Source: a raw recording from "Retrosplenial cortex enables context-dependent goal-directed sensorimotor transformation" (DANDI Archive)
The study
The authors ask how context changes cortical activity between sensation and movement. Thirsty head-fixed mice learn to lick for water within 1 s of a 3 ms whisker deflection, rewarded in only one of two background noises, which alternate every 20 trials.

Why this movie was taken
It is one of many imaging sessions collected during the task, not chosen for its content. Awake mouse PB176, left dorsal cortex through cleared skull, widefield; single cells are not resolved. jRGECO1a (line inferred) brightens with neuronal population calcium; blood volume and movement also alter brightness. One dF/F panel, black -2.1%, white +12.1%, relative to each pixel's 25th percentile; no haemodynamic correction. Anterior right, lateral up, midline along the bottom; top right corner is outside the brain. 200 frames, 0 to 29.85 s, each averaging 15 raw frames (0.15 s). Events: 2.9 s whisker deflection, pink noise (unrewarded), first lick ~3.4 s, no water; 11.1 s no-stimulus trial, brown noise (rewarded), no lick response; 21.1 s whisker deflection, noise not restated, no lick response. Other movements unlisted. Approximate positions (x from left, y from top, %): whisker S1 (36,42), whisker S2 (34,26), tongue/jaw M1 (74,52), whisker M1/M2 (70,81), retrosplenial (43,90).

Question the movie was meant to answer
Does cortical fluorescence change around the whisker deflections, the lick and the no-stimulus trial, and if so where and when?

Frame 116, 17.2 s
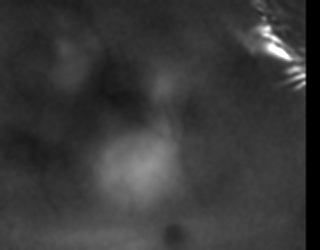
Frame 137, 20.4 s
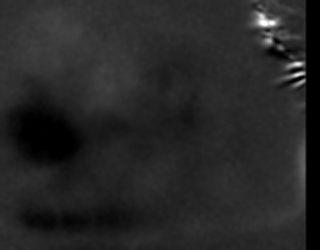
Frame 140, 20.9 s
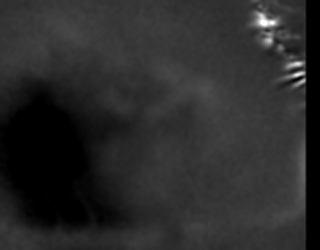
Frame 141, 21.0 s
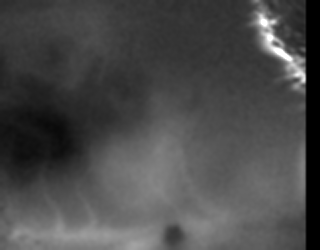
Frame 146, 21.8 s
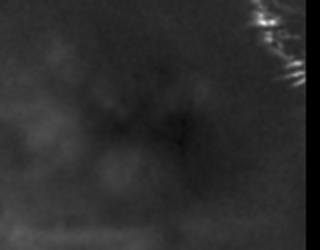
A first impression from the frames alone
Two separate posterior dips appear together, later recur as one deep silence, and end from the medial side just before the second deflection. Frames: at 20.4 s a round dip in probable visual cortex and a thin band near retrosplenial cortex are both low, with less affected tissue between. By 20.9 s one large territory is below -2%. At 21.0 s medial posterior and retrosplenial cortex have rebounded while the visual part is still low. Known: visual and retrosplenial areas are connected and often covary. Inference: the silence may follow connections rather than distance, and may end when medial or arousal-related input resumes. Fine veins stay paler than the tissue, which favours calcium loss.

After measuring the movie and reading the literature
Brief patchy silences in posterior cortex
In five of five calcium clips from four awake mice, visual cortex briefly went dim, usually together with the retrosplenial strip near the midline, which a single control clip did not show; the staggered ending seen in this clip is one event and is not a rule.

Two tests went against the mechanism, so they come first. Movement does not mark the end of such dips: 5 of 39 endings coincide with high edge motion, no more than a circular-shift null in any clip. And the visual seed predicts the spared tissue better than the retrosplenial strip (0.87 vs 0.72; 0.64 vs -0.06 after removing the global signal), so 'connections rather than distance' is not supported.

The dimming itself is seen. At 20.4 s a round patch in probable visual cortex and a thin strip near retrosplenial cortex fall to -2.1% and -1.3% with tissue between near -0.3%; by 20.85 s one territory covers both, and at 21.0 s retrosplenial cortex is at +4.0% while visual cortex is still -1.1%. 'Two dips, then one deep silence' is too simple: visual cortex stays low while the strip flickers (-1.3, +0.2, -0.6, -1.8), and the merged frame sits on the display floor.

Visual dips number 40 in five of five jRGECO1a clips from four mice and none in the one tdTomato clip. One-frame reversals of several percent are too fast for blood. Retrosplenial cortex joins 27 of 40, above a shift null in each clip, but so does tissue between; 19 are merged and only 5 two-lobed. S1 and anterior patches dip too. The tdTomato strip itself reaches -1.1%, so shallow retrosplenial dips alone prove little, and one control is few.

The ending here is one event. The same 3-4 point jump occurs in midline, M1/M2 and trunk tissue that never dipped, with an edge-motion jump, so it reads as a broad surge overlying the silence, perhaps partly motion or blood. The deflection lies in that frame, yet S1 hardly changes. Across clips retrosplenial cortex recovers first in 9, visual in 4, together in 13 of 26 co-dips.

The 25th-percentile baseline, display floor and 0.15 s averaging could produce the merged look and alternation timing, but not the visual dips. The source paper, searched by keyword, does not describe them. Nearest known is the 5 Hz bouts shared by visual and retrosplenial cortex in voltage imaging (PMC12894671); related are 3-6 Hz fluctuations in still mice (PMC7758730) and ripple-linked retrosplenial deactivation (PMC9876570). What remains new is only the calcium appearance in this task. Cause, arousal state and rhythm identity are untested; the raw 100 Hz data with pupil and face video would decide.

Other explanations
1) Silence follows connections rather than distance (reader's claim): about 10%. For: co-dips above chance in 5 of 5 clips; two lobes in 5 of 40 dips. Against: two-lobed frames are a minority of co-dip frames (main 1/10, PB176b 0/8, PB190 0/4, PB187 2/11, PB188 4/14); intervening tissue co-dips at least as often in 5 of 5 clips, and merged territory occurs in 19 of 40 dips. Outside the event the visual seed correlates more with intervening tissue (0.87) than with the RSP band (0.72), and 0.64 vs -0.06 after removing the global signal.

2) Medial or arousal-related input ends the silence: about 10% as a general rule. For: RSP first in 9, visual first in 4 of 26 scorable co-dips (4 of 6 in this clip). Against: 13 of 26 end in the same frame; 9 vs 4 is not decisive; never-dipped tissue rises equally in this event; movement does not mark endings.

3) Movement or blood artefact: dips under 5-10% (single control; visual clean; RSP control reaches -1.13). Part of the frame 141 rise about 25%: edge motion jumps, veins and midline brighten, tdTomato shows the same kind of brightening and RSP steps up to 2.2 points. Against: 5.8-point rise, equal off veins.

4) Whisker-evoked response ends the dip: about 10%. The deflection is inside frame 141, but S1 rises only +0.36 then +0.55.

5) Drowsy local OFF periods: about 25%, overlapping the main reading; no EEG or pupil.

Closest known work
NEAREST: PMC12894671 (opened): widefield voltage imaging in awake mice; spontaneous and evoked 5-Hz bouts in V1 with co-occurring bouts in RSC, cycles of depolarisation then hyperpolarisation of the V1 population, spontaneous bouts about 0.5 s. Same: the two areas, co-occurrence, brief spontaneous events. Differs: voltage, no task. Left as new: only the calcium appearance during this task, sub-baseline patches that sometimes are separate (5 of 40) and sometimes merged (19 of 40).

PMC7758730 (opened): widefield GCaMP; 3-6 Hz power in still pre-stimulus periods is higher when mice miss, cortex-wide including visual and RSP; calcium tracks local spiking to about 8 Hz. Same: method, task. Differs: power, not spatial dips.

PMC9876570 (opened): voltage deactivation after awake ripples, strongest in agranular RSC. Same: brief quiet-wake RSC deactivation. Differs: ripple-triggered; no ripples recorded here.

PMC5883328 (opened): running onset depolarises V1, auditory and limb motor cortex, hyperpolarises barrel cortex. Same: region-specific arousal effect. Differs: not dips.

Not opened (abstracts): PMC12632314, induced local ON/OFF periods in awake mice; PMC4686423, local slow waves from thalamic reticular drive; PMC6510533, bilateral ongoing fluctuations strongest near the midline.

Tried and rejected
- Duplicated or spliced frames: none.
- Vein-only recovery: rejected, 4.59 on vs 4.44 off veins.
- Connectivity map predicts the two-lobed shape: not for this seed.
- Silence confined to visual and RSP: no, S1 and anterior patches also dip.
- Movement ends dips in general: rejected, 5 of 39 ends, p 0.32-0.88.
- Stillness rule for dips: 2 of 5 clips only.
- Medial-first rule: 9 RSP first, 4 visual first, 13 tied of 26.
- First automatic dip count was contaminated by edge pixels in other4, other2 and other3; fixed-ROI counts used instead.
- Data handling: clip-specific 25th-percentile baseline and display floor set the absolute level and flatten the deepest frames (visual ROI over half at floor in 2-7 frames per jRGECO1a clip); 15-frame averaging can alias rhythms and blurs onset order to 0.15 s. These could create the merged look and the alternation timing, but not the visual dips themselves, which are absent in the equally processed tdTomato clip. Clips are 30 s excerpts, so rates are not general. Fixed atlas ROIs were used in all mice without alignment.

